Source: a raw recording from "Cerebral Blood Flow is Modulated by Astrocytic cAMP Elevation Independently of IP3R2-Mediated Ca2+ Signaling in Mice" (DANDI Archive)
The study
The authors ask whether a rise in cAMP in astrocytes, which wrap the brain's blood vessels, changes vessel diameter, and whether this needs calcium release through IP3R2. bPAC, a bacterial enzyme that makes cAMP under blue light, was expressed in mouse cortical astrocytes by AAV. The collection also includes control mice, IP3R2 knockouts, startle and whisker stimulation.

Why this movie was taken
It is one of several awake recordings of astrocyte calcium around a blue-light pulse. Female bPAC mouse, C57BL/6j, 10 weeks; somatosensory cortex from above, one-photon macroscope. Left: fluorescence of a red astrocytic calcium indicator (brighter when calcium rises); vessels are dark, single cells are not resolved. Right: smoothed change from the first 14 s (mid-grey none, white brighter, black dimmer; -32% to +32%). Blue light: 14.2 to 15.2 s; the even flash then is light leaking into the camera. The clip is an excerpt, 0 to 89.4 s, about 0.6 s per frame (3 raw frames averaged). Motion and bleaching are not corrected; blood volume, movement and bleaching also change brightness. Spatial scale not recorded; the view may be rotated or mirrored.

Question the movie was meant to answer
Does the astrocyte calcium signal change after the blue-light pulse in a bPAC mouse, and if so when, where and in which direction?

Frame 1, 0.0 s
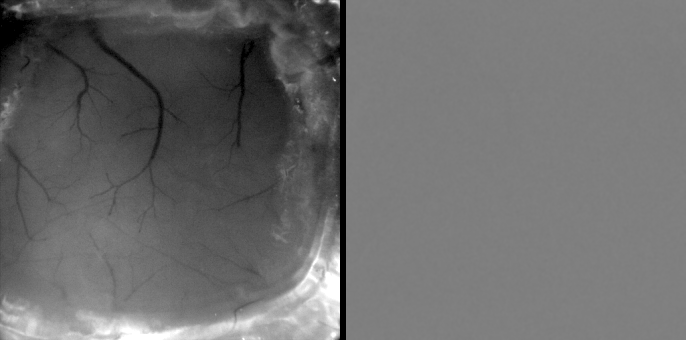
The system is the astrocyte network of an awake mouse's somatosensory cortex, together with the pial vessels that run over it. Astrocytes tile the tissue and press endfeet onto vessels, so they sit between neurons and blood supply. From other work, much of their large, cell-wide calcium release comes from the endoplasmic reticulum through IP3R2, and in awake mice noradrenaline released during arousal can trigger it across wide areas at once. Here bPAC gives these cells a second entry point: blue light makes the enzyme convert ATP to cAMP inside astrocytes, without a receptor being activated. The experiment asks whether that cAMP rise also changes calcium, and how this relates to vessel diameter.

At this moment the cortex is at rest, before any light. The calcium indicator glows throughout the parenchyma, as expected for summed signal from many astrocytes, while branching vessels stand out dark because blood absorbs light and carries no indicator. The uneven glow probably reflects expression and illumination as much as resting calcium, and the bright rim is bone or window margin rather than responding cortex. The change map is nearly uniform at zero, so no regional or cortex-wide calcium event is under way.

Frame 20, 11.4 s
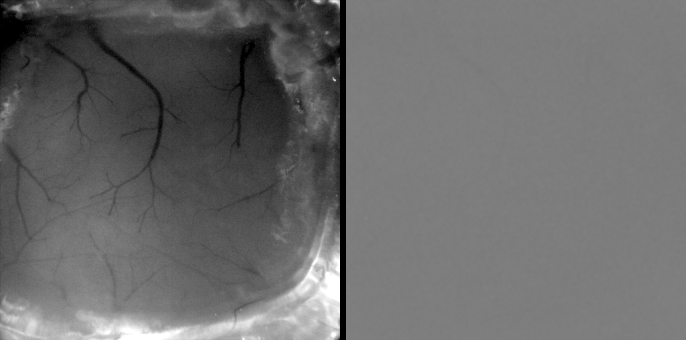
The astrocyte network stays at rest through these eleven seconds before the light. The parenchyma holds a steady calcium-indicator signal, with no patch lighting up and no wave crossing the cortex. The change map wanders slowly, from about 2% above zero at 3.6 s to slightly below it by 11.4 s. The cortex swings roughly twice as far as the bone rim, so this is not only illumination or detection. This awake animal shows no large spontaneous event of the kind arousal can trigger, though local calcium activity in single astrocytes would be averaged away here.

At 11.4 s the large pial vessel leaves a barely visible dark trace in the map, with still fainter ones along the others, just as the tissue dims. More absorbing blood in vessels and tissue would darken both, so a slow fluctuation in blood content probably explains part of the drift; the vessels are not displaced sideways, and no diameter change is visible. Because the map is referenced to this same period, near-zero values are partly expected, but the lack of any transient still gives a quiet baseline for the pulse.

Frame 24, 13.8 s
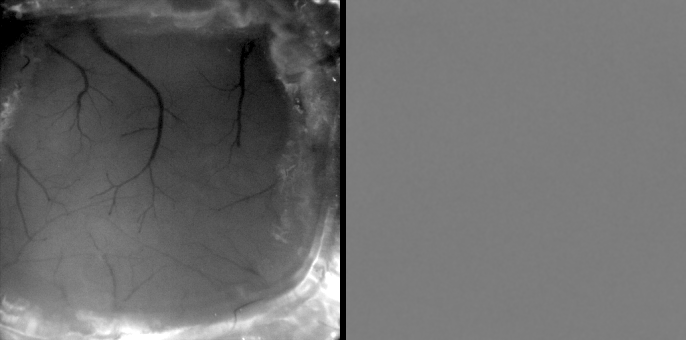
The astrocyte network did not visibly change in these last seconds before the pulse: no part of the cortex gains calcium signal, and the change map stays within about 1.5% of zero up to 13.8 s. Whatever calcium the astrocytes release at rest stays too local or too unsynchronised to show at this resolution.

The faint dark trace along the large pial vessel is clearest at 12.0 s, weakens by 12.6 s and is almost gone by 13.2 s, and the other vessels follow the same course while the tissue is at its dimmest. Such a small, shared, reversible change fits a brief rise in blood content or vessel calibre rather than a lasting dilation; the vessels do not move sideways, which makes a brain shift an unlikely cause. bPAC has not yet been driven by the blue light, so this belongs to the vessels' resting variability, and a later vascular change would have to be clearly larger or longer to be linked to astrocytic cAMP.

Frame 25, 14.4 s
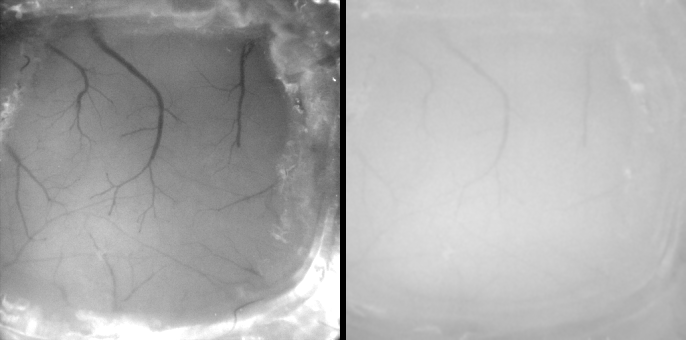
The blue light has now reached the cortex, so bPAC in the astrocytes is presumably starting to convert ATP to cAMP. The frames cannot show this, because the indicator reports calcium, not cAMP. The jump in brightness is mainly leaked blue light: it appears within one frame, and tissue and bone margin, which has no responding astrocytes, brighten together. Any calcium change in these first tenths of a second is hidden beneath it.

The pial vessels appear darker than their surroundings in the change map, but this is not evidence of dilation. Haemoglobin absorbs blue light strongly, so vessels probably return less of the leak than the parenchyma, and their outlines in the cortex look unchanged. The broad unevenness probably follows how the light spreads.

In neurons given a 50 ms flash, bPAC's cAMP signal peaked about 1.2 s after the light came on and took about 10 s to halve [PMC8522238]. In these astrocytes cAMP therefore probably keeps rising through the pulse and outlasts it.

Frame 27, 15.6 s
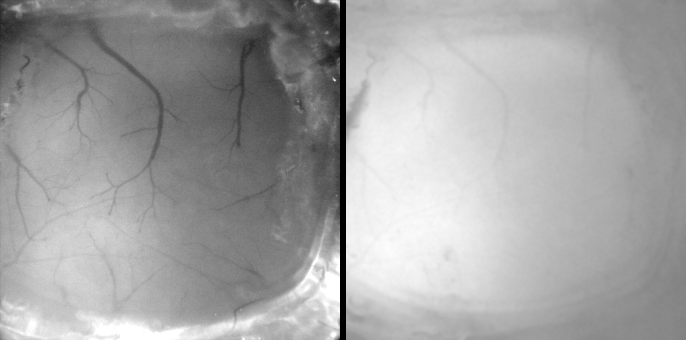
The cortical astrocytes have begun a large calcium rise, and it starts while the blue light is still on. Leak covers only part of the 15.0 s frame; with it allowed for, signal is already up by about 12% around the far branches of the large pial vessel, 8 to 10% over much of the window, only about 3% near the short, straight vessel, and not at all in the bone beside that vessel. By 15.6 s, with the pulse over, these territories reach roughly 28, 21 and 12% while that bone margin drops toward baseline, the opposite of what fading leak would do.

Near-simultaneous recruitment, with a slight lag toward the straight vessel, suggests a shared trigger rather than a slow cell-to-cell wave. bPAC-made cAMP could promote calcium release or entry. A light-evoked startle is the rival, since startle raises astrocytic calcium in awake mice [PMC6981284]; but a control mouse of the same study, given the same pulse, was back at its pre-light level by 15.6 s. The gradient may reflect bPAC expression, light dose or indicator level. The dark patch at the cortical edge brightens less than its neighbours, so it is probably covered or non-responding tissue. Pial vessels show no clear diameter change.

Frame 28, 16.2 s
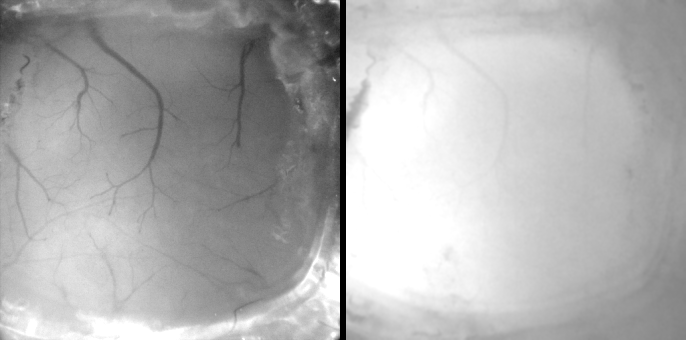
The astrocytes' calcium is still climbing a second after the blue light went off, so the response outlasts its trigger. Signal rises further across the window between 15.6 and 16.2 s, while the bone margin beside the short, straight vessel stays near +5%; the upper and lower margins brighten more, probably with light scattered from the cortex. Leak cannot explain this. Blue light can directly brighten some red indicators, but in one of them, R-GECO1, that brightening fades with a time constant of a second or less [PMC3586699] rather than growing after the pulse, and a control mouse under the same pulse shows no such rise.

The cortex around the branching vessels opposite the straight vessel now reaches the map's +32% ceiling; the fluorescence itself averages about 33% there, so little is hidden. Astrocytes near the straight vessel are also still rising, but remain weaker, at about 15%: they share the timing closely and differ mainly in size. That fits one common drive, most likely lingering cAMP, with release from stores or calcium entry beneath it.

Pial vessels brighten less than the parenchyma, as expected where blood covers the indicator, and their outlines show no clear diameter change yet.

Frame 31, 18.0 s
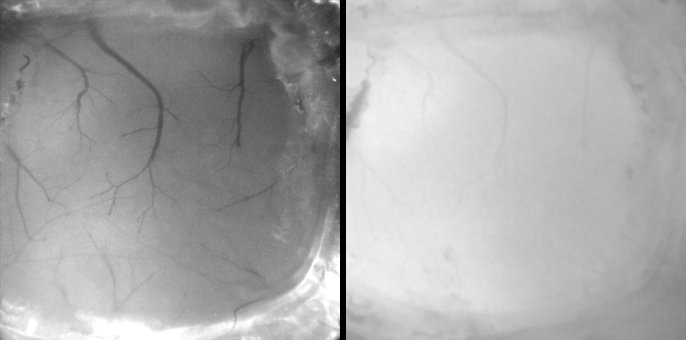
The astrocytes' calcium rise has peaked and is now falling. Over most of the window the signal holds near its maximum at 16.2 to 16.8 s, about 1 to 1.6 s after the light went off, then declines. The side near the short, straight vessel instead edges up until 17.4 s, but there the adjoining bone brightens from about 5 to 10% and the whole field slides by roughly 2% of the large vessel's width, so the mouse has probably moved and this late peak is not clearly calcium. By 18.0 s even the strongest region is below the map's ceiling, though all of the cortex remains well above baseline. The last area at the ceiling, at 17.4 s, surrounds the smaller branching vessel beside the large pial one; its peak is no higher than its neighbours', so its astrocytes hold their calcium slightly longer.

From work in neurons, where bPAC-made cAMP takes about 10 s to halve [PMC8522238], cAMP should still be raised, so calcium is probably not simply following it. Store release may be inactivating while pumps return calcium to the stores or out of the cell; a brief noradrenaline surge ending would look similar.

Pial vessels still show no clear diameter change; their faint traces in the map mainly mark a smaller brightening than the parenchyma.

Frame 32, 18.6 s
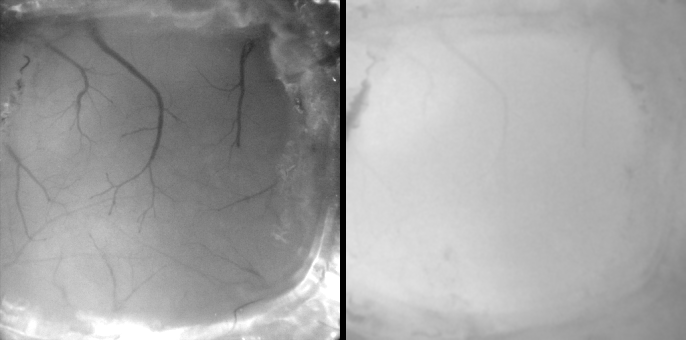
The astrocytes are still clearing calcium, and the fall is quick: in 0.6 s the signal drops visibly across the window, yet the whole cortex stays well above its pre-light level. The strongly responding territory around the smaller branching vessels loses more than the weaker cortex near the short, straight vessel, so the regional difference shrinks. No dark front crosses the tissue. That fits every region relaxing together, each roughly in proportion to its height, as expected if pumps remove calcium faster where more was released; the movie cannot identify the pumps or the release pathway.

The smaller vessels' traces in the change map fade along with the calcium signal, while the large pial vessel's remains faint. This supports reading most of them as places where blood masks the astrocytes' brightening. A growing dilation should instead deepen or widen the traces, and the vessels' outlines still show no clear diameter change.

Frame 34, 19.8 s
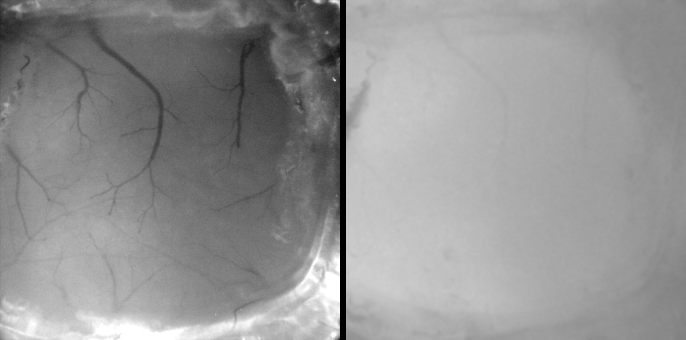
The astrocytes keep lowering their calcium, with no pause and no second rise. The signal falls in both steps between 18.6 and 19.8 s, everywhere at once. The territory around the smaller branching vessels is down to about half its peak but, at 16%, still carries about twice the signal of the cortex near the short, straight vessel, much the same ratio as at the peak. Weak and strong territories thus relax in proportion, and all of the cortex remains above its pre-light level. A shared drive is probably no longer being renewed, so calcium removal outpaces release or entry. The bone margin dims slightly too, perhaps because it carries light scattered from the cortex, so a small part of the fall may not be local calcium.

Traces of the smaller vessels and of the straight vessel in the map fade to roughly half their depth at the peak, as expected if they mark blood masking the astrocytes' brightening. The large pial vessel keeps a trace of similar relative depth. Its outline shows no clear widening, and the small displacement of 17.4 s has passed.

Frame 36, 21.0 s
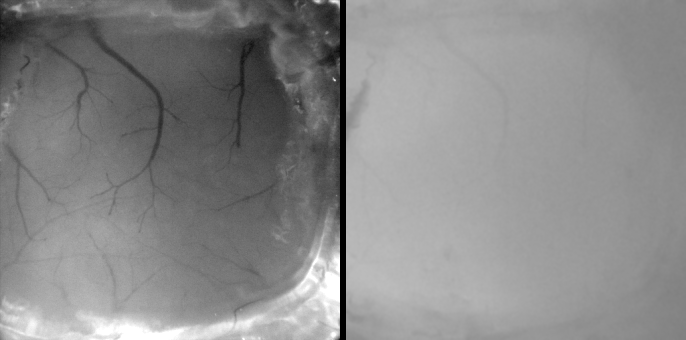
The astrocytes are still lowering their calcium across the whole window, in both steps from 19.8 to 21.0 s. The signal remains above its pre-light level, least so near the short, straight vessel and the adjoining bone margin. The cortex still relaxes together, without a dark front or a second rise.

The pial vessels now depart from simple masking. The parenchymal signal falls by a quarter to a third, yet the dark traces of the large vessel, the straight vessel and the branches hold their depth instead of fading with it. Vessels are perhaps beginning to widen or hold more blood, about five to six seconds after the light. Astrocytic cAMP, calcium or arousal could each drive that, and so could the light itself, since blue light dilates surface arterioles in mice without any light-sensitive protein [PMC5290324]. The field is not displaced sideways, so a brain shift does not explain the traces, but they are thin, and the vessel outlines show no clear widening. More blood would also absorb light, so part of the fall may not be calcium.

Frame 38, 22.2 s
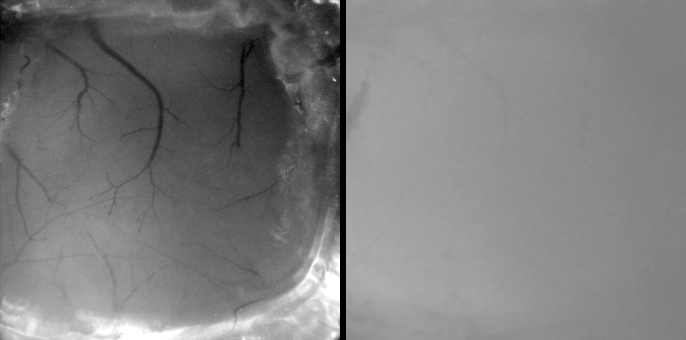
The astrocytes are close to finishing their calcium recovery on one side of the window. Signal falls in both steps from 21.0 to 22.2 s. The cortex beside the short, straight vessel is now less than 2% above its pre-light level and hardly stands out from the neighbouring bone margin, while the territory around the smaller branching vessels opposite keeps an elevation of about 8%. Since the whole window has declined together, the weaker side probably arrives first because it had less calcium to clear, not because recovery spreads from there.

The pial vessels keep the hint of extra blood alive without making it stronger. Their traces lighten a little, but the tissue signal nearly halves around the large vessel and falls by more than half around the straight one, so both remain darker than masking alone predicts. The field stays still, which argues against displacement, and the outlines are unchanged, so a slight increase in blood content is more likely than an obvious dilation. If bPAC's cAMP is still raised, as expected from other work, it is not sustaining the large calcium rise.

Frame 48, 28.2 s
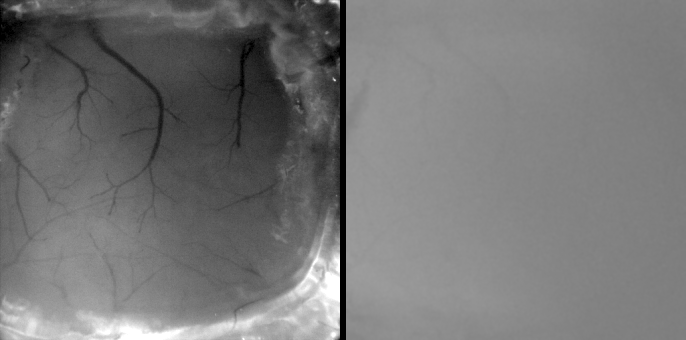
The astrocytes finish their rapid calcium recovery by about 23.4 s and enter a slow tail. The territory around the smaller branching vessels settles near 5% above its pre-light level, while the cortex beside the short, straight vessel is about back to it. Most of the released calcium has probably been removed; the residue could be weak continuing release or entry under lingering cAMP, slow indicator unbinding, or a baseline offset.

A small, brief, cortex-wide brightening interrupts the tail: signal climbs about 3% by 26.4 s and is gone by 27.6 to 28.2 s. Renewed calcium could contribute, but the vessels suggest blood. Their dark traces are still distinct at 22.8 s, when little calcium signal is left to mask, lighten just as the tissue brightens at 26.4 s, and return by 28.2 s. In the main response the relation was the opposite, because more astrocyte signal made the vessels stand out darker. A passing fall in blood content would brighten vessels and tissue together. The traces suggest vessels holding slightly more blood for several seconds after the light; their outlines show no measurable widening, and the field does not shift.

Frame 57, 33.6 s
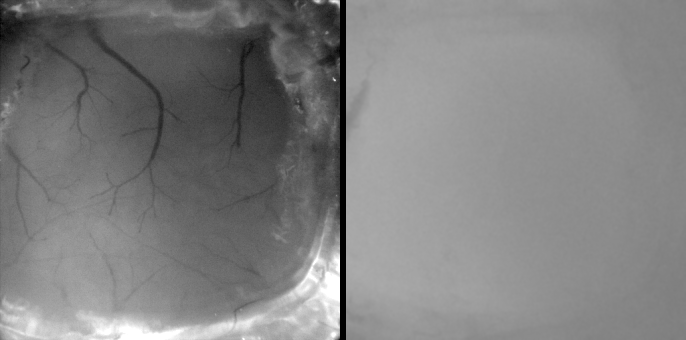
The slow decline in the astrocytes' signal has stopped, and two weak cortex-wide rises follow. The first lifts the cortex by 1 to 2% at 31.2 to 31.8 s and slips back by 32.4 s; the second adds about 4% in a single step at 33.6 s. The increase is far smaller than the response to the light. It is largest where that response was largest, around the smaller branching vessels, but the bone margin rises by more than half as much, so cortex and margin separate only slightly.

Renewed release or entry under lingering cAMP could produce this, as could a small arousal event. The vessels point at least partly to blood instead: the large pial vessel's dark trace is distinct at 33.0 s and vanishes in the same step in which the tissue brightens. Calcium in the surrounding astrocytes should make it darker, as it did after the pulse, whereas less blood would brighten vessel and tissue together. The field does not shift. The dark patch at the cortical edge deepens only because it brightens less than the cortex around it, so it gives no sign of movement.

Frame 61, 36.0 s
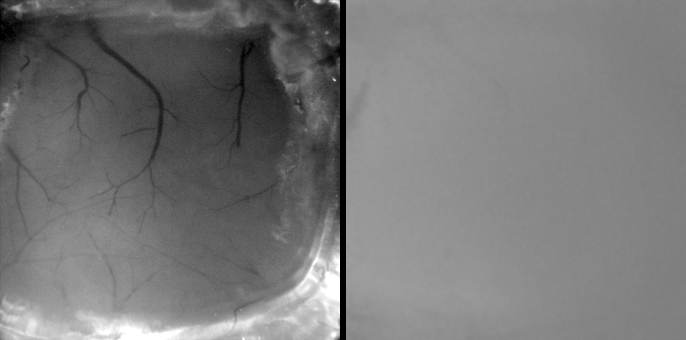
The astrocytes do not build the weak rise into a sustained response. The cortical signal reaches a small maximum at 34.2 s, about 10% around the smaller branching vessels, then falls at each step to 36.0 s. The cortex near the short, straight vessel returns close to its pre-light level and again nearly blends with the bone margin, while the territory around the smaller branching vessels opposite stays about 5% above. If calcium contributed to this bump, release or entry was brief and soon cleared, more like a small arousal event than a steady drive from lingering cAMP.

The large pial vessel's dark trace returns from 34.8 s and is clear at 35.4 s, as the cortex dims, with the straight vessel and branches following. Blood returning to vessels and tissue would darken both, so a passing dip in blood content probably explains much of the bump. The field has not moved, which leaves little room for displacement, and the vessel's outline shows no clear widening.

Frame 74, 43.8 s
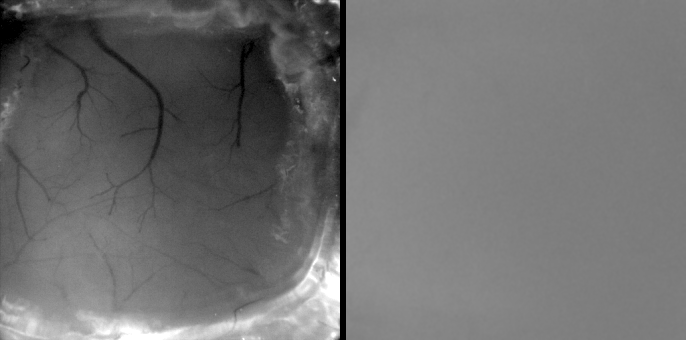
The astrocytes have lost most of the small signal left over from the response. The territory around the smaller branching vessels stays near 4 to 5% from 36.0 to 40.2 s, apart from one small cortex-wide bump of about 2% at 37.8 s, then falls to about 3% by 41.4 s and 2% by 43.8 s. The cortex near the short, straight vessel sits just below its pre-light level, as does the bone margin. Because the residue is disappearing, the fixed baseline offset I considered at 28.2 s now looks unlikely. Pumps probably cleared the last excess calcium as weak release or entry ended, but bleaching or slow changes in blood could give the same gentle decline. If cAMP is still raised, it is not holding calcium up visibly.

The pial vessels' dark traces fade over this interval, the large one to a remnant and the straight one entirely, lightening further with the 37.8 s bump. The extra darkness that followed the light has therefore been reversible, with no lasting dilation in the outlines. The dark patch at the cortical edge fades because the cortex around it has dimmed.

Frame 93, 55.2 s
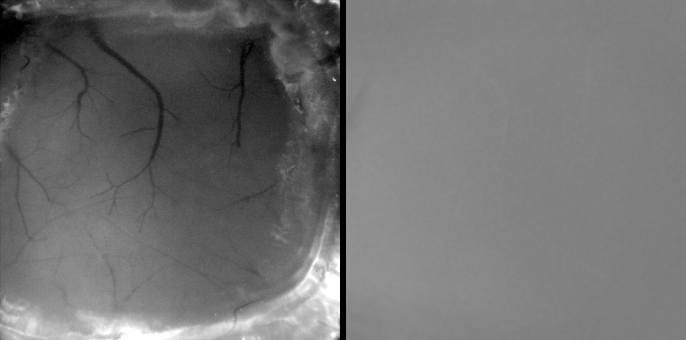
The astrocytes show no new calcium response between 43.8 and 55.2 s. The cortical signal wavers close to its pre-light level, slightly higher at 49.2 s, lower at 53.4 s and higher again at 55.2 s, by about 2% each time and without a trend. The territory around the smaller branching vessels keeps an elevation of 1 to 4%. If cAMP remains high, it is not driving visible calcium release forty seconds after the pulse.

The vessels may now be doing something different: from about 48 s, and most clearly at 55.2 s, the large pial vessel and the short, straight vessel leave faint traces brighter than their surroundings, the reverse of their earlier dark ones. The traces are only slightly stronger than the resting fluctuation before the light, and they brighten when the tissue does. Slight narrowing or less blood would let more tissue fluorescence through, perhaps as vascular tone drifts or an arousal effect reverses. The field is not displaced sideways, so a brain shift is an unlikely cause. No diameter change is visible in the outlines.

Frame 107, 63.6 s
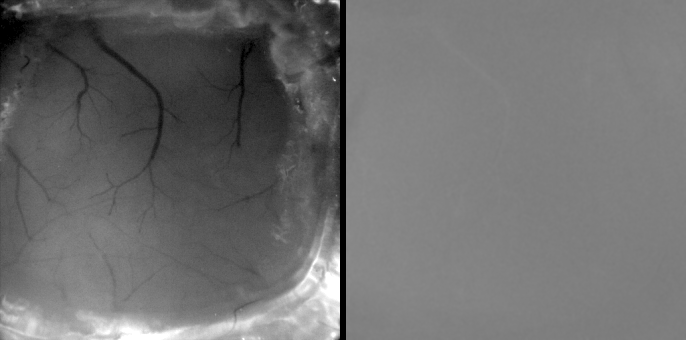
The astrocytes remain at rest, with no renewed calcium response almost fifty seconds after the pulse. The slightly raised signal of 55.2 s peaks at 55.8 s, then drops to its pre-light level by 58.2 s and stays there within flicker. The cortex dims more than the bone margin in that fall, and the large vessel's bright trace disappears with it, so the bump, like the one at 33.6 s, probably reflects a passing dip in blood content, with weak arousal-linked calcium as a possible contributor. The field does not move during it. Lingering cAMP, if present, is not producing visible sustained release.

The large pial vessel's bright trace, gone by 58.2 s, returns faintly at 60 to 61 s and is clearer at 63.6 s, and the straight vessel carries a similar faint one. Two vessels changing together in a still field make slight narrowing or less blood more plausible than displacement. The traces are weak and the outlines unchanged, however, so lasting constriction is not shown.

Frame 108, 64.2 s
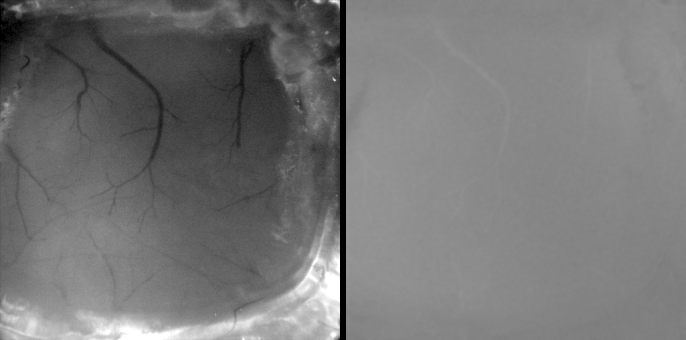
The astrocytes may be starting a small, cortex-wide calcium rise, about 49 s after the pulse. In one 0.6 s step the signal lifts by about 3% across the whole window, well short of the light response and without a focus or travelling front. The side near the short, straight vessel and the adjoining margin brighten as much, so the rise is not confined to responding tissue. Dark marks appear at the edge beside the straight vessel, and the field slides by about 1% of the large vessel's width, so the mouse has probably moved. Arousal-linked noradrenaline acting on astrocytes would fit this better than a delayed effect of cAMP, but one step does not establish an event.

The large pial vessel's bright trace doubles, the straight vessel's strengthens too, and several smaller branches now show one. Vessels running in different directions could be narrowing slightly or holding less blood, which would also brighten the tissue. Renewed movement keeps displacement possible, and the outlines show no clear constriction.

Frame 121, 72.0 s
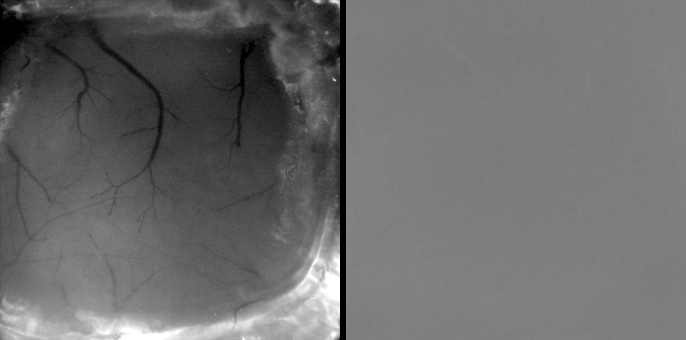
The astrocytes may have gone through a small, brief calcium rise across the cortex, which is over by 72.0 s. The signal grows to about 6% by 65.4 to 66.0 s, then falls until the whole window is about at its pre-light level. At 65.4 s the cortex stands out from the bone margin, most clearly around the smaller branching vessels, where the light response was also strong. At 66.0 to 66.6 s, however, the margin beside the short, straight vessel brightens as much as the cortex, while the field is displaced by about 2% of the large vessel's width. Movement therefore explains part of the brightening. The pairing fits movement with arousal-linked noradrenaline, followed by calcium clearance, better than delayed cAMP action.

The pial vessels do not sustain the narrowing I considered. The large vessel's bright trace weakens by 65.4 s and is thin and partly dark at 66.6 s, while the tissue is still bright. Astrocyte calcium masked by blood, blood returning, or the displacement could each do that. Once the field settles, a faint bright trace returns, clearest near 70.8 s, with no clear diameter change in the outlines.

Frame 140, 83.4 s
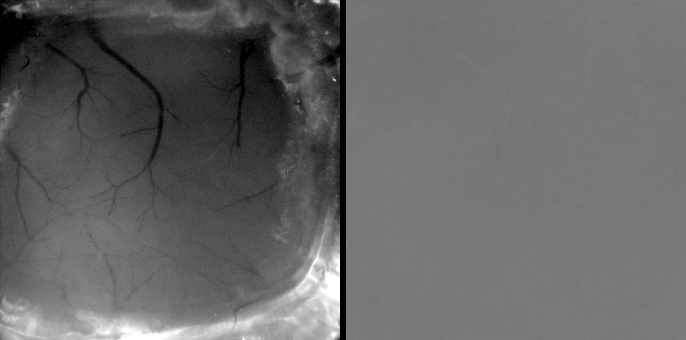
The astrocytes show no new calcium event between 72.0 and 83.4 s; the signal only drifts to about 2% below its pre-light level. The sag is shallow, with small upward wobbles around 78.6 and 82.2 s. Cortex and bone margin dim together, and the territory that responded most strongly to the light no longer differs from the rest. That points mainly to bleaching or illumination drift, not to a calcium undershoot, although a weak one spread across the cortex cannot be excluded. If bPAC's cAMP is still raised more than a minute after the pulse, it is neither sustaining nor visibly suppressing calcium at this scale.

The large pial vessel carries a thin bright trace through most of this interval, and so does the upstream, wider part of the straight vessel; the branches show none that stands out from their resting fluctuation. The traces lighten when the tissue does, as blood content would make them. The field does not move, so slight narrowing or less blood is more likely than displacement; the vessel outlines show no clear diameter change.

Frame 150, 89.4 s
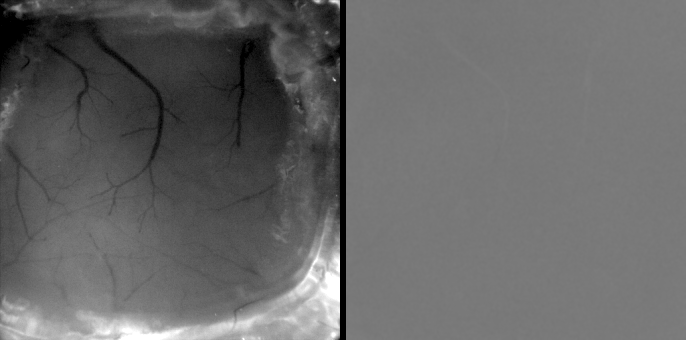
The astrocytes end the recording at rest. Their signal dips to almost 4% below its pre-light level by 85.8 s and recovers to about 2% below by 88.2 to 89.4 s. Cortex and margin move together, the cortex somewhat more, and the pial vessels' bright traces fade with the dip and return with the recovery. A small fluctuation in blood content fits that better than calcium; illumination or detection flicker may add to it. The recovery also suggests that the sag I described at 83.4 s is not simply progressive bleaching. The field is still and the outlines show no clear diameter change.

Across the movie, then, astrocyte calcium rose once, strongly and almost everywhere. The rise began during the one-second light pulse, peaked one to two seconds after its end, and fell to a small residue within about seven seconds, although cAMP probably outlasted it. A control mouse of the same study showed no such rise after the same pulse, which makes cAMP the likelier cause than indicator photoactivation, and less strongly than startle. One control animal is not proof, and IP3R2 is not tested here.

